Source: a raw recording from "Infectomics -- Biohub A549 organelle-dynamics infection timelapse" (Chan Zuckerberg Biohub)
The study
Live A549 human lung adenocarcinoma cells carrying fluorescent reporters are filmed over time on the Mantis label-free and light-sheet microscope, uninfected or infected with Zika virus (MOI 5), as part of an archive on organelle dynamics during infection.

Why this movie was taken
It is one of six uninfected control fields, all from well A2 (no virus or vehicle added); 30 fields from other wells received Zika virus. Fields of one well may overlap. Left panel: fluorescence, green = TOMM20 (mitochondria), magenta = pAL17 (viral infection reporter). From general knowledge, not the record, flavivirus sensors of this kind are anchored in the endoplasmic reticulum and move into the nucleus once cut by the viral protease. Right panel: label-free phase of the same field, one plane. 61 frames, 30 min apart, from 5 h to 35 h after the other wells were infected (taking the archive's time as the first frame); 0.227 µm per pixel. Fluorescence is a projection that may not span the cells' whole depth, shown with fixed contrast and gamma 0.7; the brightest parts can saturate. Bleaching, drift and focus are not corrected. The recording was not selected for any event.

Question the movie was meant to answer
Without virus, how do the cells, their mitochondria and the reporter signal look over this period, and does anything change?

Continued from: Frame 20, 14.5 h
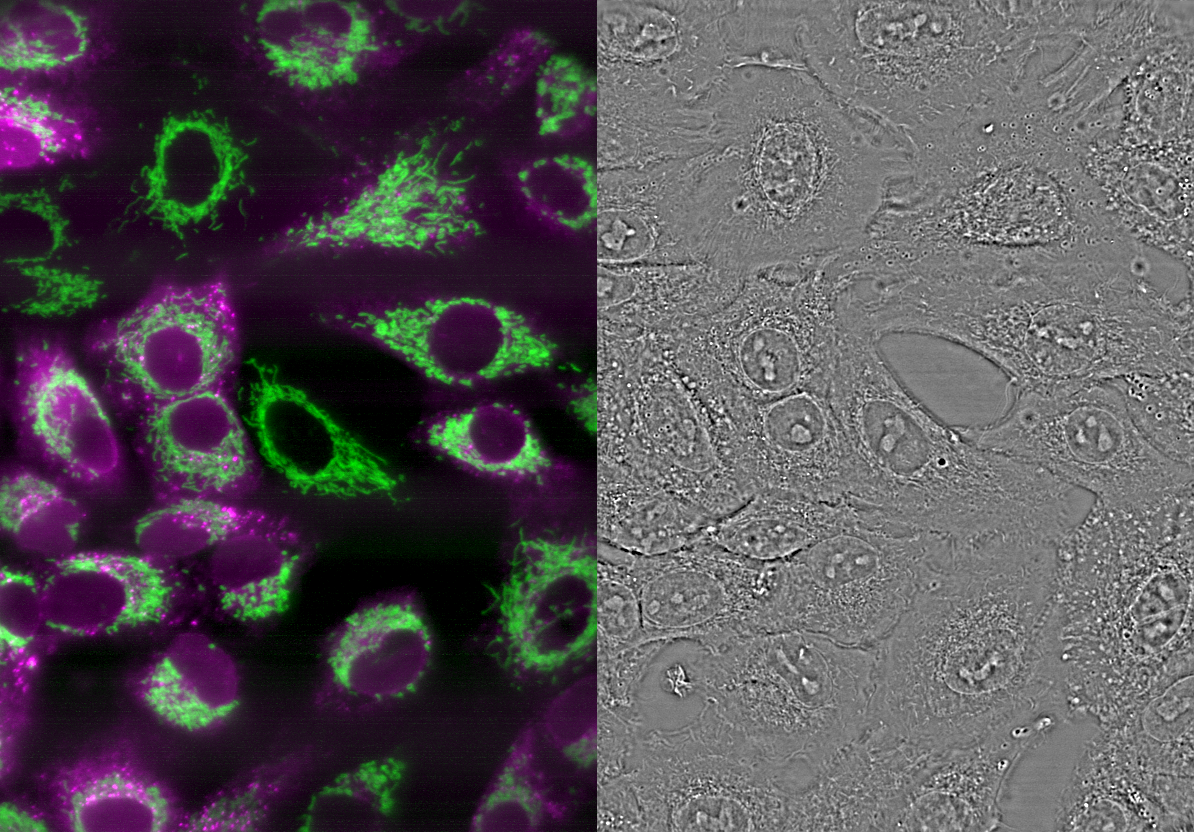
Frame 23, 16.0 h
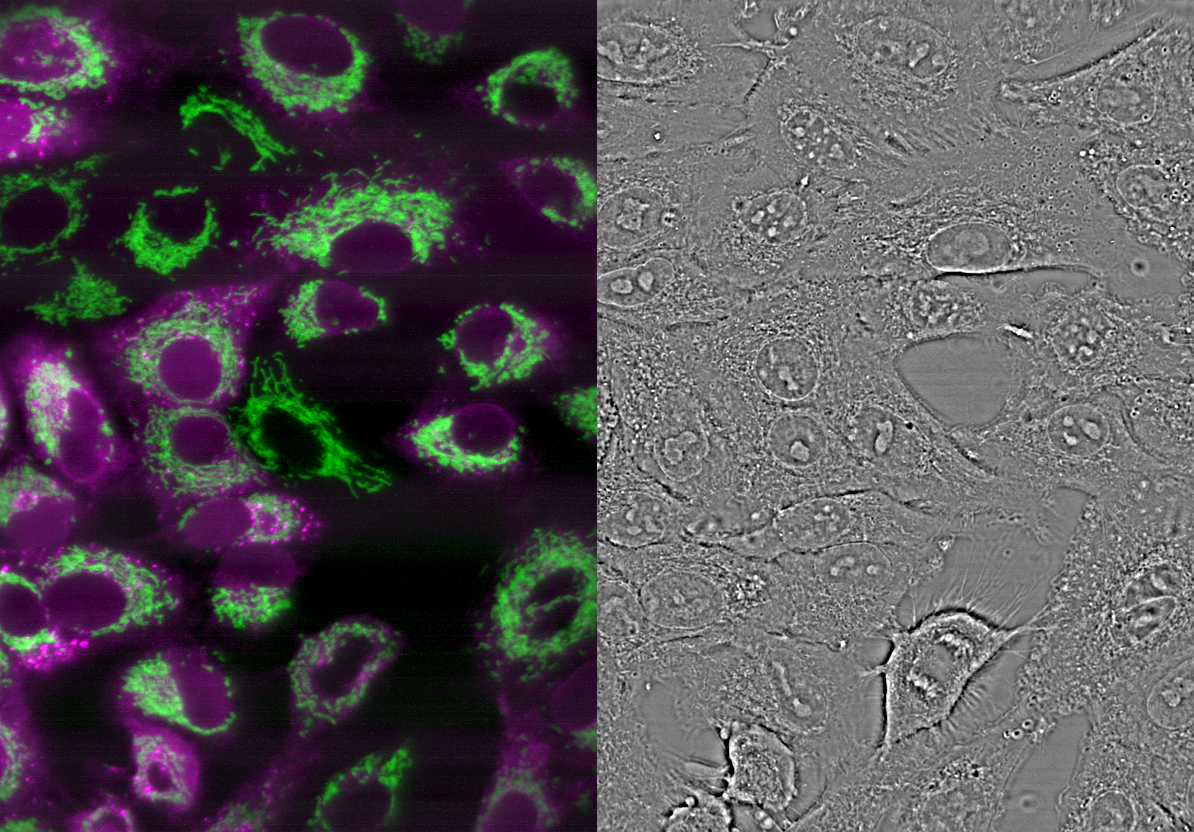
Division comes in a burst: three cells clearly enter mitosis within 1.5 h, and a fourth probably does. The upper pAL17-poor cell contracts onto retraction fibres with condensed chromosomes at 15.0 h, becomes two cells by 15.5 h and has nucleoli again by 16.0 h. Both daughters still lack visible pAL17, so the deficit is inherited, favouring absence or stable silencing of the construct.

The pAL17-positive cell bordering the oval gap divides in parallel, losing smooth nuclear reporter at 15.0 h and regaining it in both daughters. Its mitochondria become shorter and more separate, perhaps through mitotic fission, then gather to one side of each new nucleus. Below, another cell reaches anaphase at 16.0 h, with mitochondria encircling two chromosome bars; its retraction opens a new gap. A strongly positive cell near the lower left gives way to two compact cells, probably daughters.

The large upper-right cell's mitochondria shift aside, exposing an intact pAL17-positive nucleus. A network lying across a nucleus can therefore imitate the reporter loss of mitosis, and rounding or chromosomes in phase are needed to tell them apart.

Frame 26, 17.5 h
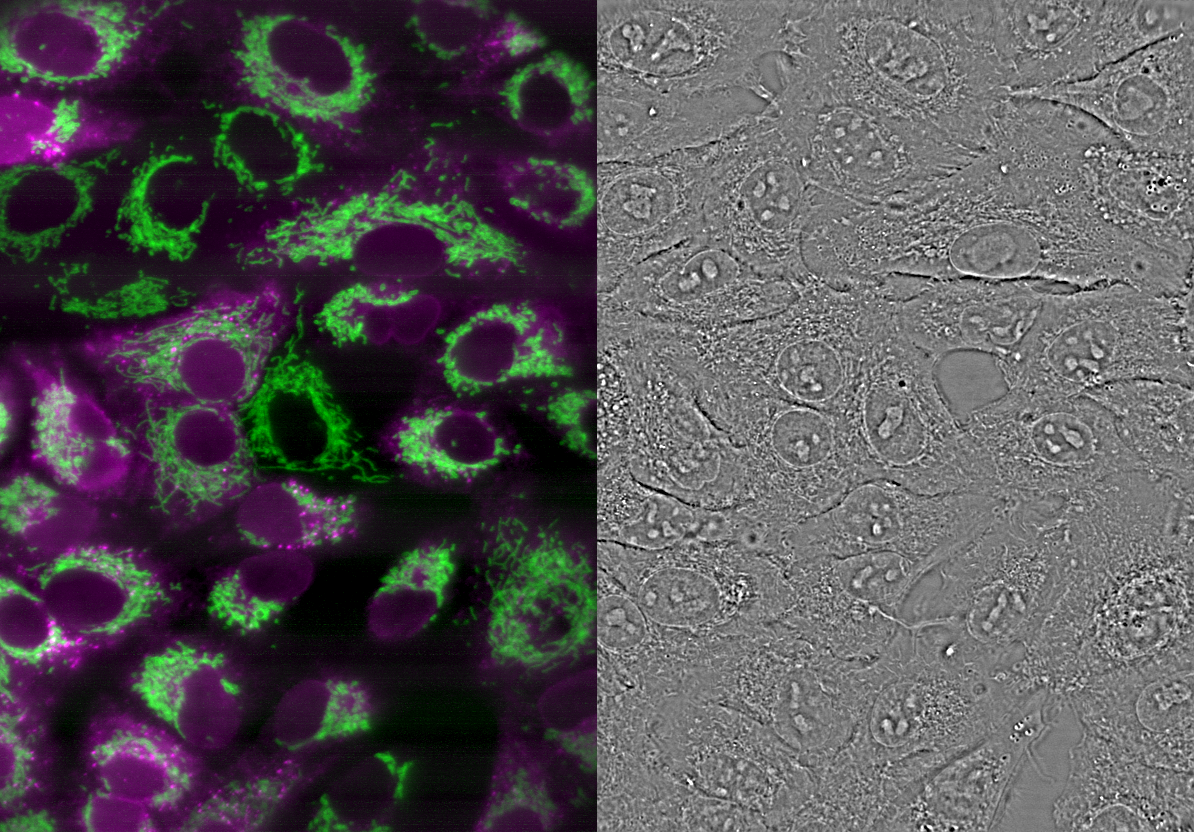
The burst of divisions resolves into interphase cells, and the layer closes over the space they left. The anaphase cell becomes two flat daughters with smooth pAL17-positive nuclei by 16.5 h, and nucleoli are clear by 17.5 h, the same fast reporter refilling as before. Their mitochondria stay clumped on one side; the lower daughter's clump swings around its nucleus to the opposite side. The compact lower-left pair also flattens, supporting my reading of them as daughters.

Both upper pAL17-poor daughters remain reporter-negative while their mitochondria open into a ring and a broad crescent, so the deficit persists beyond division.

Respreading daughters nearly fill the gap opened by mitosis, and the oval gap shrinks. The cell above it acquires a notched nucleus, with mitochondria arching beside it, perhaps from cytoskeletal squeezing. The central pAL17-poor cell turns triangular, sending filaments into its corners.

In the binucleate cell, mitochondria spread over the nuclei, but it remains flat, so mitosis cannot be inferred.

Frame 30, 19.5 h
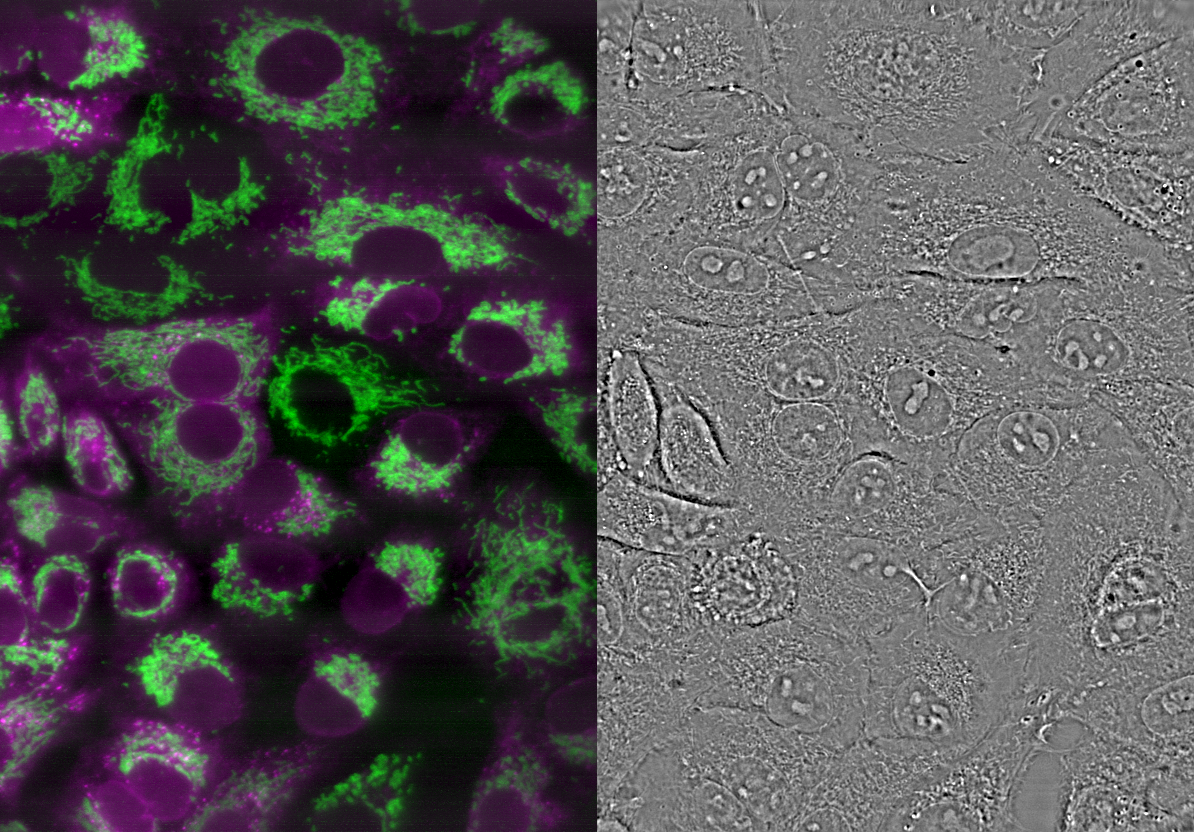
The control cells keep cycling, with two more divisions along the left side, and the layer closes the oval gap as its neighbours spread. The lower dividing cell is in interphase at 18.0 h; by 18.5 h it has drawn in and lost its even nuclear pAL17, probably through nuclear envelope breakdown. It forms two round daughters by 19.0 h, which flatten around smooth pAL17-positive nuclei by 19.5 h. Their mitochondria encircle the nuclei, unlike the one-sided masses after some earlier divisions, so the layout of inheritance varies. The cell above is a sphere with dispersed mitochondria at 19.0 h and two thick, elongated daughters by 19.5 h. At upper left, a cell contracts and loses its clear nucleus, then shows a smaller one, possibly another division cropped by the margin.

The upper pAL17-poor daughters crawl back together until their nuclei nearly touch, still reporter-negative. The central pAL17-poor cell rounds its ring and extends filaments to one side. The binucleate cell keeps two intact, closely apposed nuclei, with mitochondria over and around them, and does not enter mitosis.

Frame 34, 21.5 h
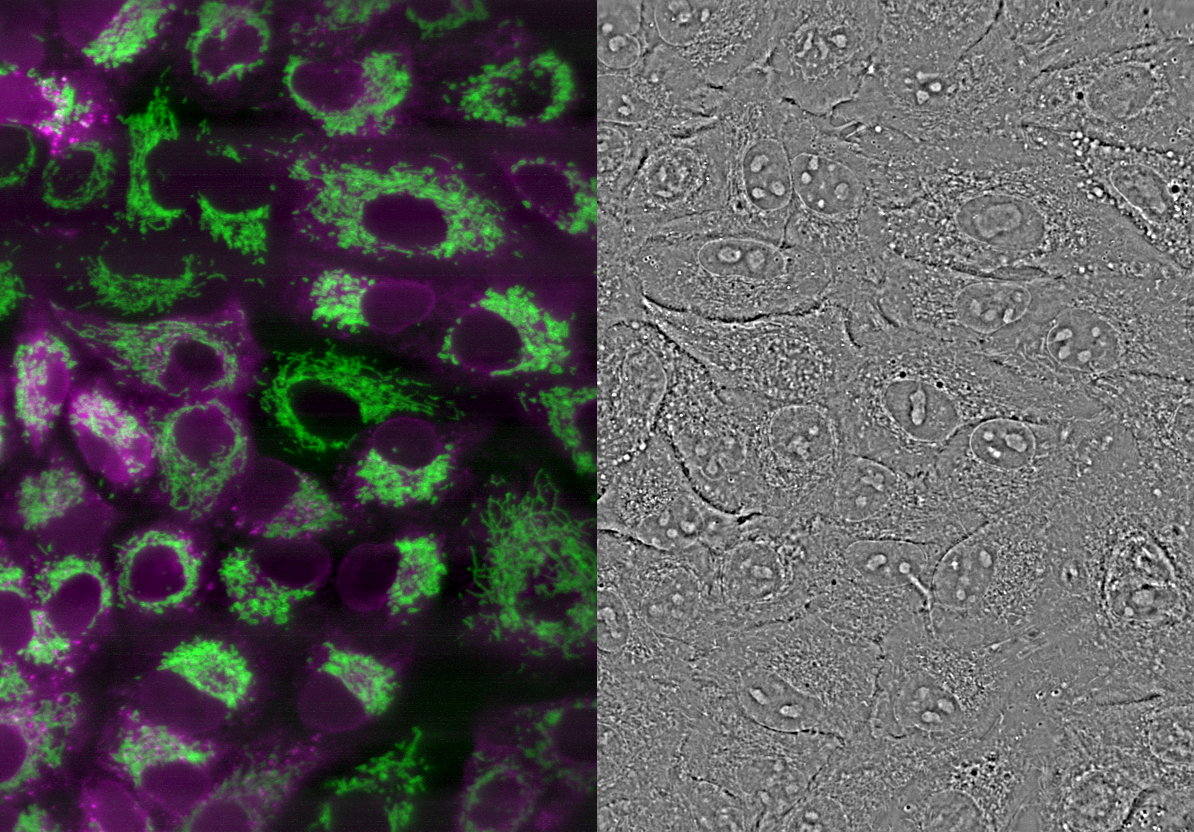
The control cells keep cycling, with two more divisions across the upper part of the field. The large cell with the broad mitochondrial ring contracts by 20.0 h and shows a bar of condensed chromosomes in phase, its TOMM20 network dispersed through a still angular body. Two daughters appear by 20.5 h and have interphase nuclei by 21.5 h, with mitochondria ringing one and lying mostly beside the other. A weakly labelled cell at the left margin rounds at 20.5 h and becomes two cells with mitochondrial rings by 21.5 h.

The upper of the two stacked cells beside the central pAL17-poor cell may follow: at 21.5 h its nuclear profile shrinks and its phase outline blurs while filaments crowd in, but it has not rounded.

The thick left daughters flatten slowly. The strongly positive upper-left cell gathers brighter pAL17 puncta, perhaps aggregates or lysosomes, so this also happens without virus. The upper pAL17-poor daughters stay negative, their mitochondria drawn to one side of each nucleus.

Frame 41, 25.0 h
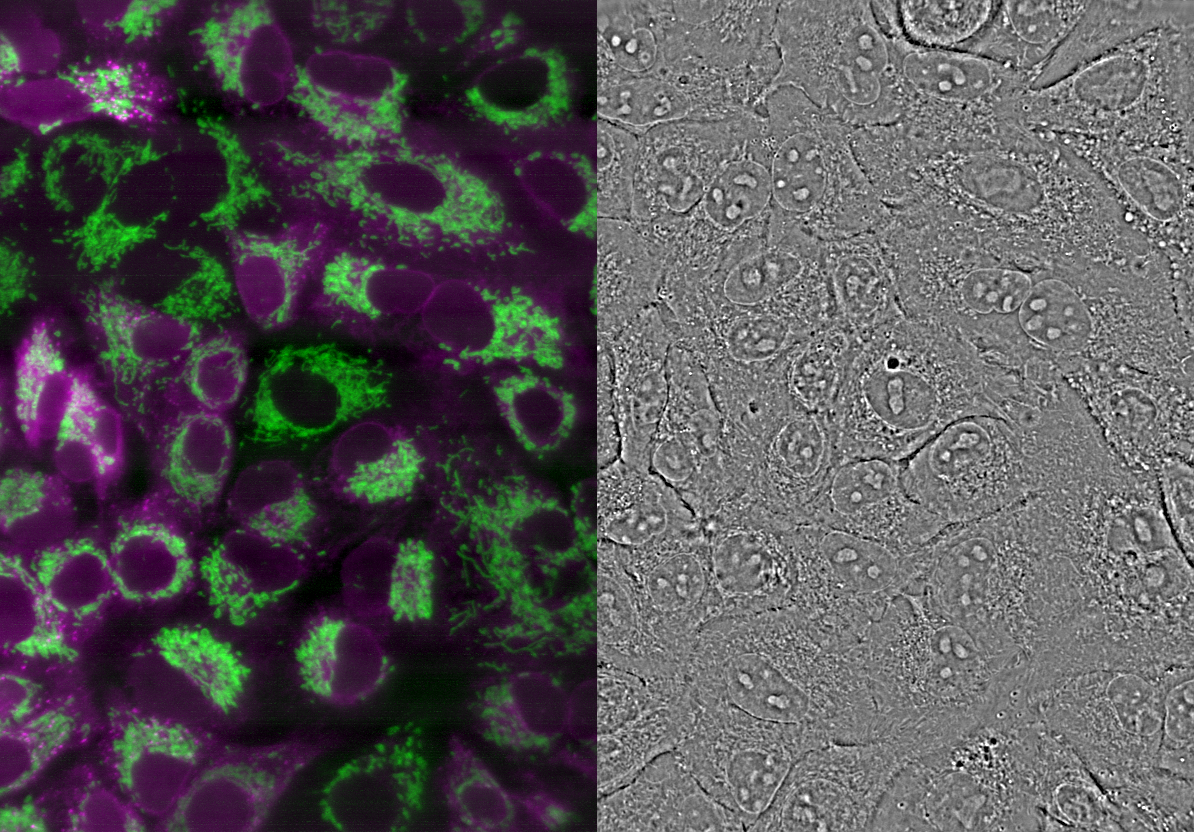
Divisions are making the layer denser, as both stacked cells beside the central pAL17-poor cell divide in turn. The upper one, suspected earlier, is two round daughters by 22.0 h, so its shrinking nuclear profile and crowding filaments were indeed mitotic entry. The lower one still has an intact pAL17-positive nucleus at 23.0 h and is two small cells by 24.0 h. All four daughters have smooth nuclear reporter by 25.0 h, and their networks remain filamentous, one daughter having moved away from its sister. Other cells round at the right, lower and top margins; the right-hand one, knobbly at 22.5 h, is flat around a mitochondrial ring by 23.0 h, so it probably divided rather than died.

The central pAL17-poor cell withdraws its long filaments as it compacts, and gains a dark perinuclear body, perhaps a droplet or vacuole. The thick left daughters' mitochondria cluster, exposing pAL17-positive nuclei. The upper pAL17-poor daughters stay negative, and the binucleate cell does not divide.

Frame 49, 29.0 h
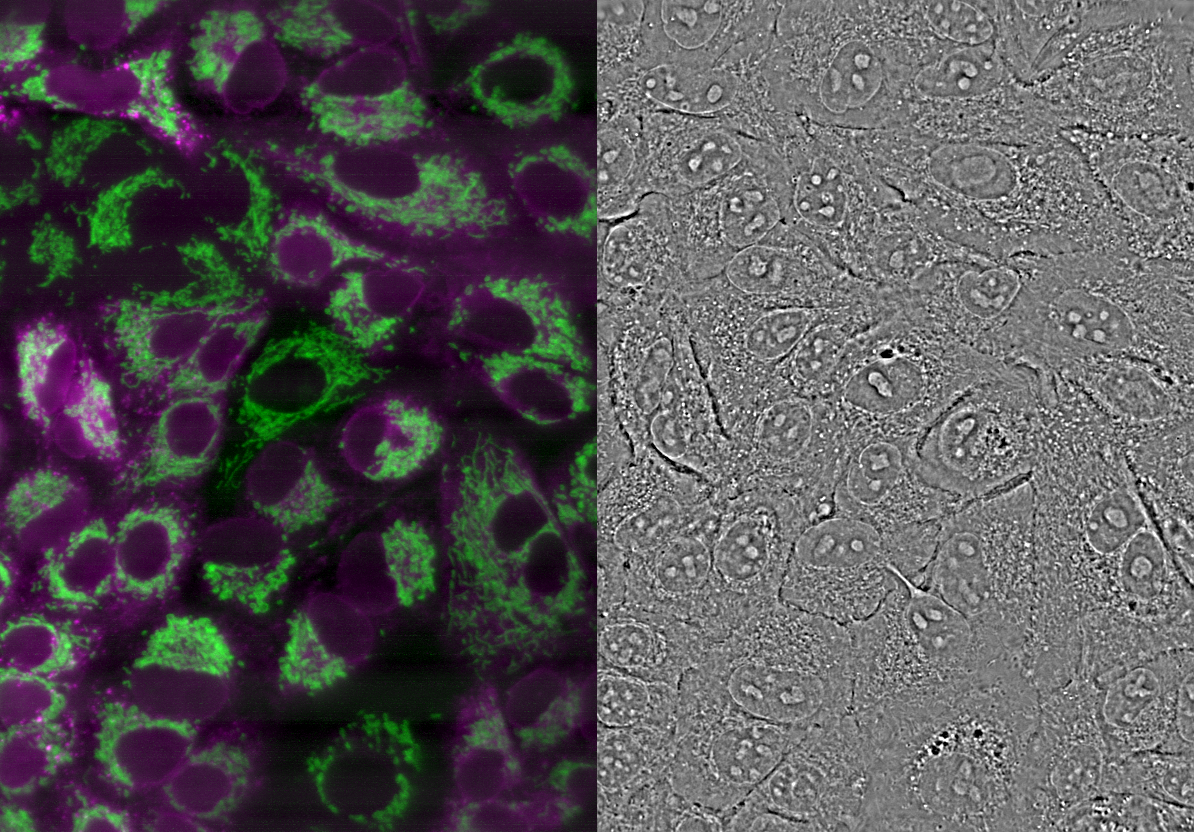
With the layer now nearly continuous, no cell in the middle of the field divides, and most of the change is crawling and internal rearrangement. Division continues at the margins. A pAL17-positive cell at the bottom draws in at 25.5 h; by 26.0 h a small thick cell lies there with puncta but no even nuclear reporter, and a smooth nucleus follows by 26.5 h. At the lower left, a cell rounds at 27.5 h with its even nuclear pAL17 gone, and a compact cell with a smooth reporter-positive nucleus and a mitochondrial crescent lies there by 29.0 h. A pAL17-poor cell at the left margin also rounds at 28.0 h and has respread by 29.0 h. All three are cropped, so they are only probable divisions. The rounded top-margin cell has also flattened.

The central pAL17-poor cell reverses its earlier compaction. From 27.5 h it elongates, and by 29.0 h mitochondrial filaments fill a tail between its neighbours, while its dark body flattens or breaks up. The strongly positive upper-left cell keeps most of its mitochondria at one end of its elongated nucleus.

The large cell near the lower edge, itself pAL17-poor, carries dark granules around its nucleus, perhaps lipid droplets or vacuoles. Its mitochondrial ring looks short and beaded, but it already did at 19.0–20.0 h, before the granules stood out, and long filaments persist in the binucleate cell, so any fragmentation is local and need not follow from the granules. pAL17-poor cells stay negative, and none shows a clear nuclear gain beyond the cell cycle.

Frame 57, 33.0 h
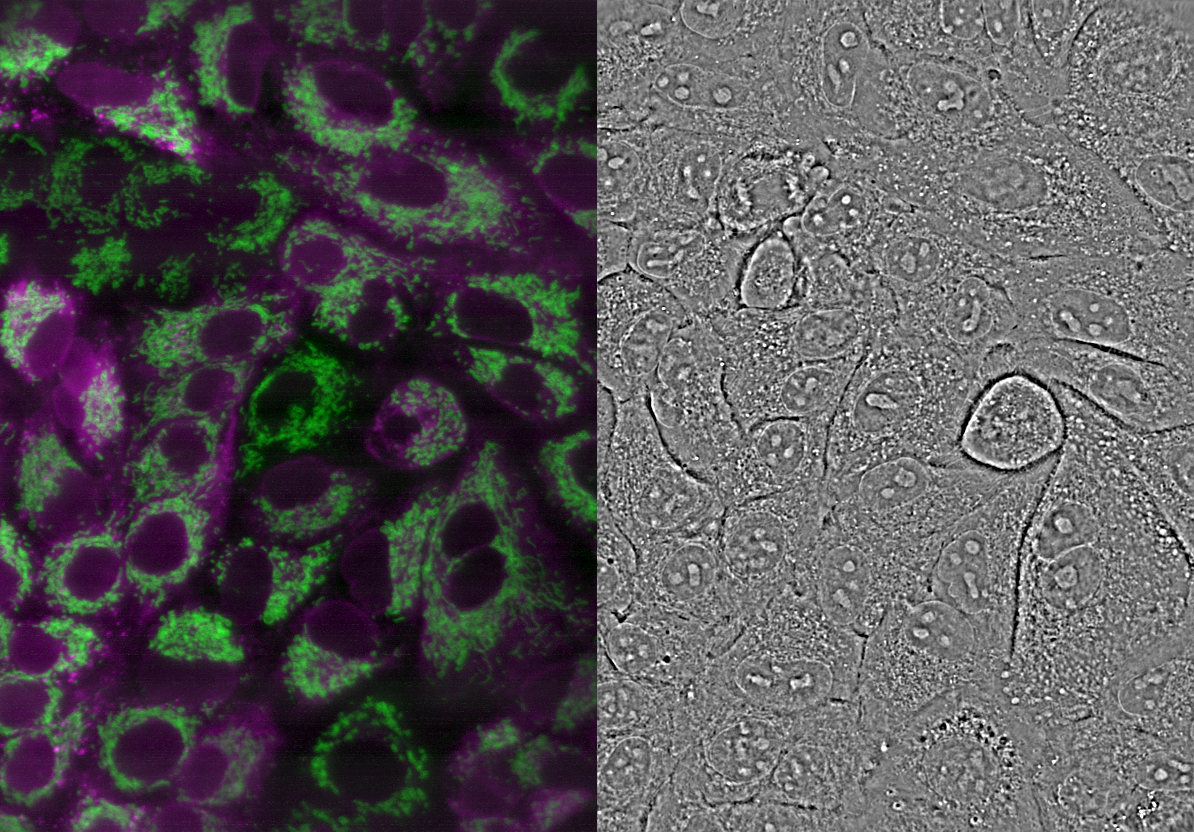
Even in a nearly continuous layer, the control cells still divide, so crowding has not stopped their cycle. Two neighbouring pAL17-poor cells divide almost together. The lower one draws in from 31.0 h and is a sphere with sparse, scattered mitochondria by 32.5 h; by 33.0 h a tapered body stands in its place with a second small cluster of mitochondria beside it, probably in its sister. The upper one still has nucleoli at 32.0 h and loses them by 32.5 h as its mitochondria open around the nuclear area. By 33.0 h it holds two well separated chromosome plates and its edge is blebbed, so it is in late anaphase, and the blebbing belongs to division rather than death. This cell can be followed back to one of the two daughters born at about 15.5 h, giving a full cycle of roughly 17.5 h in an uninfected cell under imaging. No pAL17 appears in any of them, so the deficit has lasted through a whole cycle.

The pAL17-positive cell right of the central pAL17-poor cell keeps a smooth nucleus through 32.5 h. By 33.0 h it is a sphere with no even nuclear reporter and dispersed mitochondria, so it has probably entered mitosis.

The central cell withdraws its tail by 30.5 h, again reversing its elongation, and mitochondria later crowd partly over its nucleus. The granule-laden cell keeps its beaded ring, and the binucleate cell still does not divide.

